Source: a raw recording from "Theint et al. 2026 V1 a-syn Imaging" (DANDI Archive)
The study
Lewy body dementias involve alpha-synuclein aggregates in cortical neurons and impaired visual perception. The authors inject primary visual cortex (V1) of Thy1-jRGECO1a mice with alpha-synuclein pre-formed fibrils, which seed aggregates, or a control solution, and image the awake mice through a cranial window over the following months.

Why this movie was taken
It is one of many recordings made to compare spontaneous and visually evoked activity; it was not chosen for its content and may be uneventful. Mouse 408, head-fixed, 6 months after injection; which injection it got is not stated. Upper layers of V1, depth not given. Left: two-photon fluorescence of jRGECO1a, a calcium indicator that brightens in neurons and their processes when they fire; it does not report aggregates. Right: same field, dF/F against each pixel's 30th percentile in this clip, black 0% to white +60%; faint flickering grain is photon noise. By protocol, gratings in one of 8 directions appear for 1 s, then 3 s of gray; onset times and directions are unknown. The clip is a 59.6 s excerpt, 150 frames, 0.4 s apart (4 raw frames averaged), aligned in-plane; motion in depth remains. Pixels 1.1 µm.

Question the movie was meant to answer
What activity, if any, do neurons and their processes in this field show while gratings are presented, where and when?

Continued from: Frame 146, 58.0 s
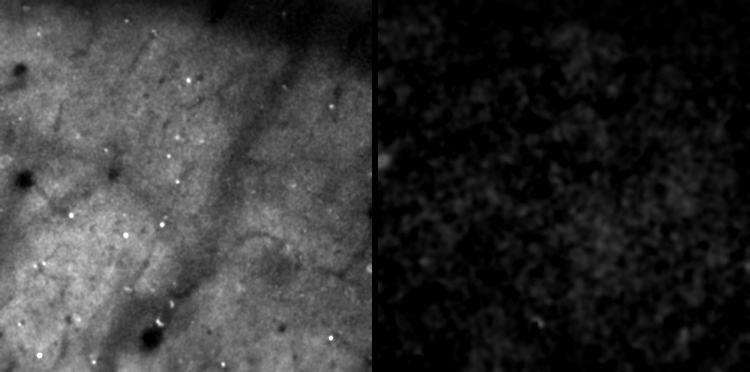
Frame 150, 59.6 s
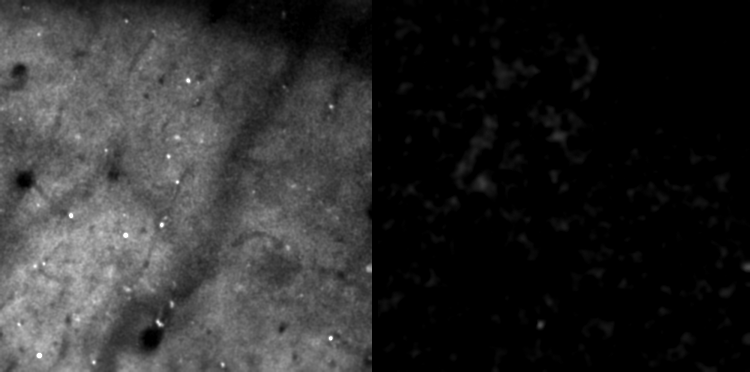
The weak shared rise in the neuropil fades, and the superficial V1 network ends the clip almost quiet. Diffuse dF/F persists at 58.4 s, mainly right of the vessel shadow, breaks up by 58.8 s and nearly vanishes by 59.2 s, consistent with falling input and calcium clearance. The left-edge soma dims with it and is gone by 58.8 s.

As the field dims, a short elongated source lights up beside the left vessel's thin capillary at 58.8 s, to nearly 50%, and is gone by 59.2 s. This is probably a local dendritic or axonal transient, although a structure briefly crossing focus is possible. At 59.6 s faint curved patches appear in the upper-left neuropil, and the spot beside the upper shadow returns weakly, close to 12 s after 47.6 s. The spot by the lower vessel still matches a punctum.

The large vessel's shadow is again widest at 59.6 s, as it has been late in every 4 s block of the clip. A vessel rhythm this regular, with small neural sources sharing its period, is best explained by the gratings, while the shared neuropil rises and the somatic bursts stay irregular.

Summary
Superficial V1 here holds a dense felt of pyramidal dendrites and axons, with a few somata at the edge of the plane. Spikes and synaptic input raise their calcium, which jRGECO1a reports. The neuropil alternated between near silence and shared rises of a few to about 12% dF/F, clearest at 0.4-0.8, 6.0, 7.6, 10.4-10.8, 16.0, 17.6-18.0, 19.6, 24.4, 31.6, 38.4 and 48.0 s, with weaker ones at 44.4-45.2 and 53.6 s. It was quietest at 20.4, 27.2-28.0 and 40.4-41.2 s. Bright puncta did not brighten with these rises, which rules out laser or gain changes, and depth motion was too small to explain most of them.

Three ring-shaped somata about 12 µm across fired in brief bursts: one at the left edge at 6.0, 24.4-26.0, 38.8-39.2 and 57.6 s, one in the upper-middle neuropil at 5.2 and 44.4-44.8 s, and one near the right edge at 14.0 and, more weakly, 49.2 s. Their surroundings stayed in focus. Other local transients, at 10.8, 45.2 (star-shaped) and 58.8 s, were probably dendrites or axons.

The large vessel's shadow widened and narrowed every 4 s, widest late in each 4 s block counted from the start of the clip.

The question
The movie answers much of it. Activity consisted of shared neuropil rises, sparse somatic bursts and small local transients, at the times and places above. Part of the tissue followed the stimulus period: the vessel shadow's strongest rhythm was exactly 4 s, and 25 of the 100 most active small sites had 4 s as their dominant period. Other grating recordings of this mouse show the same excess (36 and 44 of 100); a spontaneous recording from another mouse does not (5 of 100). The 4 s rhythm is therefore probably grating-driven. In awake mice 1 s of sensory stimulation is enough to dilate penetrating arterioles [PMC9780254], so functional hyperemia is the likely vessel response.

The large shared rises and the somatic bursts kept no clear 4 s rhythm and fit spontaneous activity or arousal at least as well. Direction tuning and true latencies cannot be read without onset times and directions. One animal with unstated injection says nothing about alpha-synuclein.

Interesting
1. A spot left of the lower vessel was active near 8.0, 16.0-16.8, 19.6, 24.4, 28.4, 32.0, 48.4 and 52.4 s, and one beside the upper shadow near 7.6, 11.6, 19.2, 31.2, 42.8, 47.6 and 59.6 s. They could be direction-selective dendrites or small somata that skip non-preferred gratings. Confidence in the 4 s timing is fairly high; in direction tuning, low, and vessel movement beside them is not fully excluded. Test by sorting their responses by direction and comparing with gray-only periods.

2. The vessel shadow reached its maximum in the last 1.2 s or first frame of every 4 s block. This could be dilation of a pial vessel after each grating, or a small stimulus-locked brain movement. Confidence is high in the rhythm, moderate in dilation. Test with a plasma dye, and ask whether fibril-injected mice lose the coupling.

3. Many bright puncta held their positions from 0 to 59.6 s. jRGECO1a accumulates in lysosomes in Thy1 lines [PMC6181368], so they may be such deposits, or lipofuscin. Confidence is high that most are stable, low on identity. Test with LAMP1 and phospho-synuclein staining and spectral imaging, in both injection groups.

